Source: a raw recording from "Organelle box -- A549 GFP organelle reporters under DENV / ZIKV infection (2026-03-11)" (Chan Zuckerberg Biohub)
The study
Live A549 human lung adenocarcinoma cells, each well carrying one GFP-tagged organelle marker, were imaged in 3D every 6 h on a spinning-disk confocal, as uninfected controls (two wells) or after adding Dengue or Zika virus. The collection allows one marker to be compared across these conditions.

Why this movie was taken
It is one of 9 Zika-well fields (well D4) with this marker; there are also 9 Dengue and 17 uninfected fields. It was not chosen for what it shows and may be uneventful. Left panel: GFP-tagged RPL36, a marker for ribosomes, as a maximum projection that may not span the full cell depth, gamma 0.7, fixed contrast, brightest parts may saturate. Right panel: label-free phase of the same field, one plane, reconstructed from brightfield. 0.353 µm per pixel. Only 4 frames, at 0, 6, 12 and 18 h after the first frame; filming began a few hours after virus was added, exact delay and dose not given. No channel reports which cells are infected. Cells can move, divide or detach unseen between frames. Bleaching, drift and focus are uncorrected. Fields of one well may overlap and are not independent replicates.

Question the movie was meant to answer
Do the distribution or brightness of the RPL36 signal, or the shape and number of the cells, change over 18 h in a Zika-exposed well, and does any change differ from uninfected wells?

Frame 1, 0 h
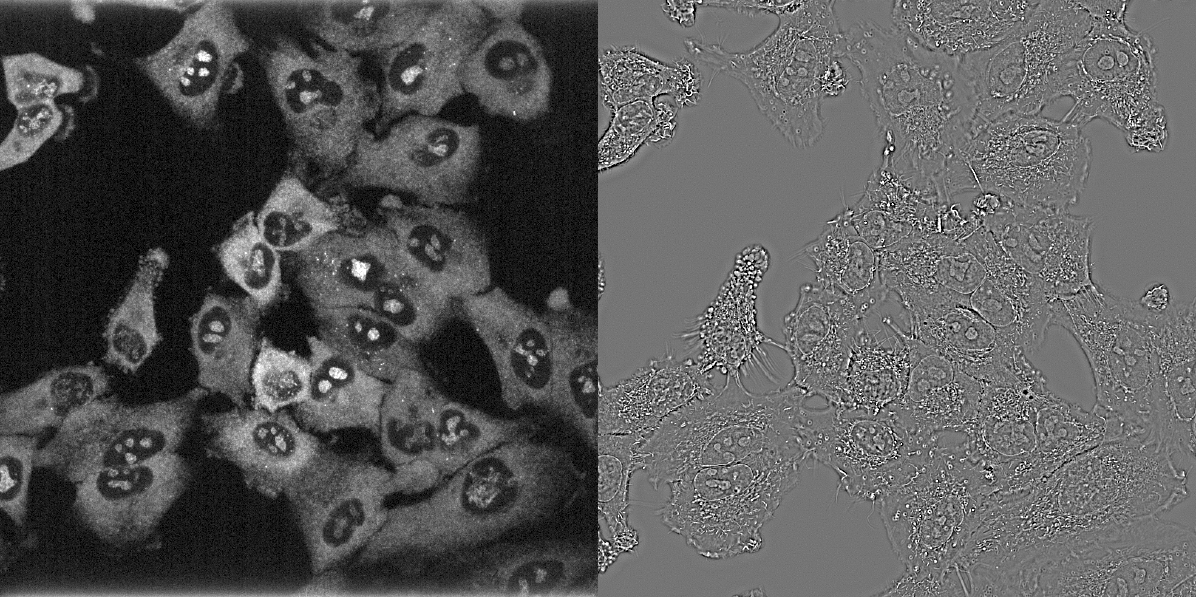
These A549 lung carcinoma cells carry GFP on RPL36, a protein of the large (60S) ribosomal subunit, so the signal traces ribosome production as well as finished ribosomes. RPL36 is made in the cytoplasm, imported into the nucleus, built into pre-60S particles in nucleoli and exported for translation. Zika virus has no ribosomes of its own. Its plus-strand RNA genome is translated by host ribosomes at the ER, and in other work flaviviruses remodel the ER and dampen host translation. The experiment asks whether that demand alters ribosome distribution or the cells themselves.

At this point, a few hours after exposure, the production line looks intact in most cells: one to several bright nucleoli sit in a dark nucleoplasm, surrounded by a diffuse, ribosome-filled cytoplasm. Most cells are flat and well spread in an incomplete sheet. Some smaller cells have brighter cytoplasm, perhaps because they are thicker or express more tagged protein. Two adjoining cells extend ruffles into open space and have many small nucleolar bodies, possibly daughters still rebuilding nucleoli after division. One isolated, tapered cell bears a knobbly tail and spiky retraction fibres, with weak nucleolar signal; it may be migrating or stressed. None of these differences identifies an infected cell.

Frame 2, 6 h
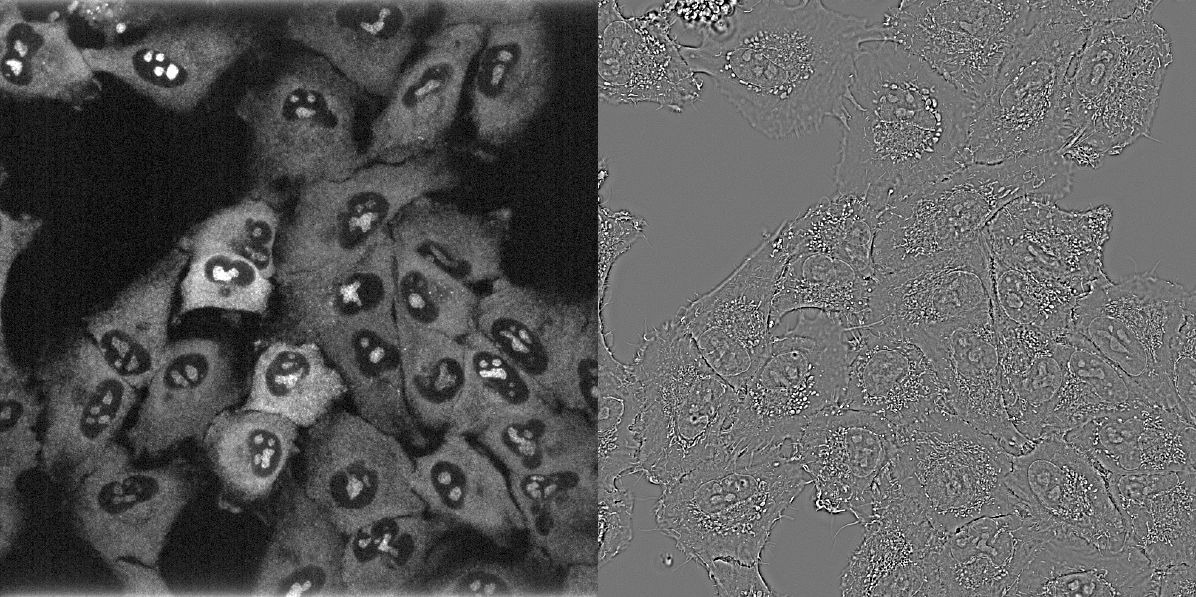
The cells keep making ribosomes while the sheet spreads and rearranges, with no clear virus-like change in RPL36. Nucleoli remain bright and cytoplasmic signal diffuse, so neither nucleolar loss nor obvious perinuclear ribosome clustering is visible. This cannot rule out early infection or reduced translation, because RPL36 reports where ribosomes are, not how active they are.

One small, bright cell near the centre, if it is the same cell, has enlarged its nucleus (roughly 115 to 185 µm² in projection) and replaced many specks with a few large nucleoli. That fits recovery after division, when small nucleolar bodies fuse as rRNA synthesis resumes. The isolated tapered cell has probably spread rather than vanished: a flat cell now has its nucleus in the same place, about twice as large, with distinct nucleoli and an extension pointing the way the old tail did. The ruffling pair's corner also holds a flatter cell with large nucleoli.

In the brighter touching pair, the upper cell's nucleus is lobed and curves around cytoplasm. It was already notched at 0 h, so this shape did not arise in this interval.

Coarse phase granules ring the nuclei of two upper cells, probably vesicles or lipid droplets, which is not specific to Zika. A rounded, granular cell at the top edge carries scattered RPL36 specks and blebs, so it is more likely dying than dividing.

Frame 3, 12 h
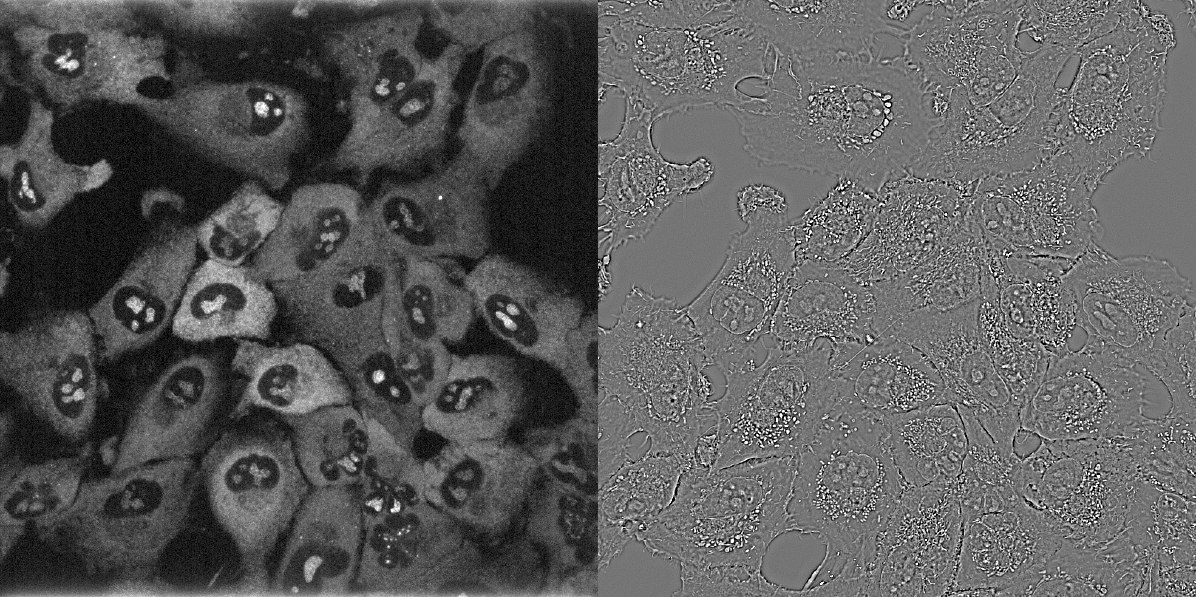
Ribosome production continues in most cells, but several nuclei are indented or split. In the brighter touching pair, the upper cell's nucleus, lobed from the start, now forms a crescent around a rounded patch of cytoplasm with about two-thirds of the surrounding RPL36 signal, and its nucleoli are faint. Its lower neighbour keeps a bright nucleolus but has a smaller notch beside a similar patch, and the granule-ringed cell near the top has its nucleus flattened against a fainter one. In other work, Zika replication vesicles in A549 cells gather on one side of the nucleus at the microtubule-organising centre (PMC13288479), so infection is plausible here. A normal Golgi-centrosome region sits in the same place and could also exclude ribosomes. Uninfected wells contain indented nuclei too, with smaller, vaguer hollows, so shape alone cannot identify infection.

Lower down, three adjacent nuclei consist of many small lobes. Two keep solid bright nucleoli; the third, a rosette, holds only scattered specks, as does another lobed nucleus at lower right. One may be the three-lobed nucleus seen nearby at 6 h. Faulty division or nuclear fragmentation could produce this, and multi-lobed nuclei also occur in uninfected wells. Neighbours keep migrating, one extending a blunt process into open space.

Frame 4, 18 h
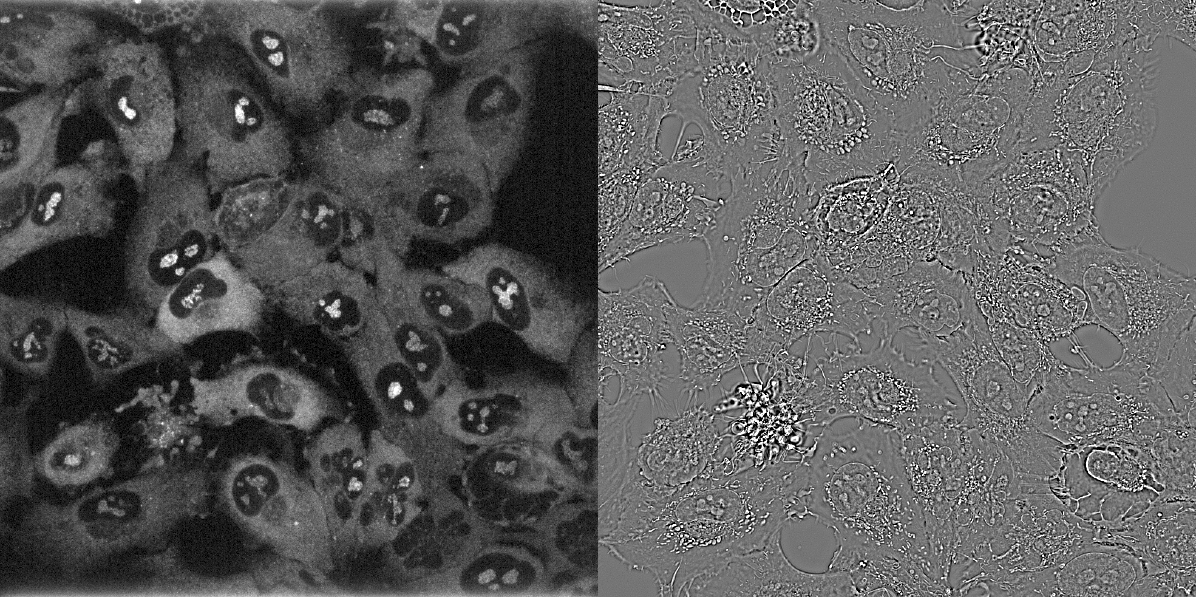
Several cells are now dying or badly damaged, while most neighbours still build ribosomes in bright nucleoli. The crescent-nucleus cell has probably become the mottled oval in its place. Its nucleoli and nuclear-cytoplasmic contrast are gone, its RPL36 signal is about a quarter lower and its phase outline is sharp, fitting collapse with leaking membranes better than mitotic rounding. Its brighter neighbour survives with a deeper nuclear notch, a larger patch holding about half the surrounding RPL36, and a lacier nucleolus. Two lower cells now show similar patches pressed into their nuclei. One is the bright cell with ragged, retracting edges, beside a cell broken into blebs and fragments. Another cell near the top edge has shrunk, leaving long retraction fibres. At lower right a cell has contracted inside a hard outline, surrounded by RPL36-poor chambers, and foamy vacuoles fill a cell at the top edge.

The rosette nucleus and the lobed one at lower right, speckled at 12 h, now lack visible nucleoli, so ribosome assembly has probably faltered there. Two neighbouring lobed nuclei keep theirs.

Four uninfected fields show no comparable cluster of disintegrating cells at this time, while a second field of this Zika well also has rounded, vacuolated cells. A cytopathic effect is therefore more plausible, though no marker confirms it. Zika can cause ER-derived vacuoles and paraptosis-like death (PMC6971992). Two adjoining cells with reticulated nucleoli at left may be recent daughters, though no division was captured.

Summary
These A549 cells make RPL36 in the cytoplasm, assemble it into large ribosomal subunits in nucleoli, then export the subunits for translation, which Zika must borrow. At 0 and 6 h, most cells show bright nucleoli and diffuse cytoplasmic ribosomes while the sheet spreads; one cell's nucleolar specks appear to give way to larger bodies, perhaps recovery after division. One cell at the top edge is probably already dying at 6 h. By 12 h, several nuclei are indented by rounded, ribosome-poor patches, and a group of lower nuclei is split into many lobes. By 18 h, a crescent-nucleus cell has probably collapsed into a mottled oval, another has broken into blebs, a third has shrunk onto retraction fibres and a fourth has contracted within a hard outline. Two speckled, lobed nuclei have lost visible nucleoli, and foamy vacuoles fill a cell at the top edge. Most survivors keep bright nucleoli, so damage is cell by cell. Virus is a plausible cause, but no marker shows who is infected.

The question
Partly answered. Mean RPL36 signal over cell area falls about 15% in 18 h, but four uninfected fields from two wells fall 7 to 20%, so no Zika-specific brightness change is evident. The area covered by cells rises from 57 to 73%, and it also rises in every uninfected field, so there is no clear net loss of the sheet. Local changes differ more. Broken or strongly rounded cells are conspicuous at 18 h here, less so in a second field of this well, and scarcely present in the uninfected fields. Bright phase granules per cell area rise about 40% in both Zika fields and fall 40 to 53% in the uninfected ones, although focus and overall phase contrast could contribute. Indented or lobed nuclei occur in uninfected wells too. The two Zika fields share one well, so these differences are suggestive only.

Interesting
1. Indented nuclei hold rounded patches with roughly half to two-thirds of the surrounding RPL36 (12 and 18 h), larger and clearer than the hollows found in uninfected cells. In A549 cells, Zika replication vesicles cluster at the microtubule-organising centre (PMC13288479), so viral compartment and Golgi-centrosome region would occupy the same place. The shape is clear, the cause uncertain. Stain for viral dsRNA or NS3 with ER and Golgi markers, and score control wells blind.

2. Several lower cells have many-lobed nuclei at 12 h. Two keep bright nucleoli at 18 h, whereas a rosette and another lobed nucleus go from specks to no visible nucleoli, if they are the same cells. Faulty division is likely for the lobes; nucleolar loss suggests that rRNA synthesis later failed in some. Zika can add centriole-protein foci and misplace spindles in other human cells (PMC5303270), but lobed nuclei also occur here without virus. Image DNA and lamin every few minutes.

3. Coarse granules increase in the Zika fields while vacuoles appear in a few cells at 18 h. The granules may be lipid droplets, which Zika increases in neuroblastoma cells (PMC9992922), or swollen endosomes. The foamy cell resembles the vacuolation of paraptosis-like death (PMC6971992). Confidence is low. Lipid, ER and endosome labels would separate these, and caspase inhibition would test the death pathway.

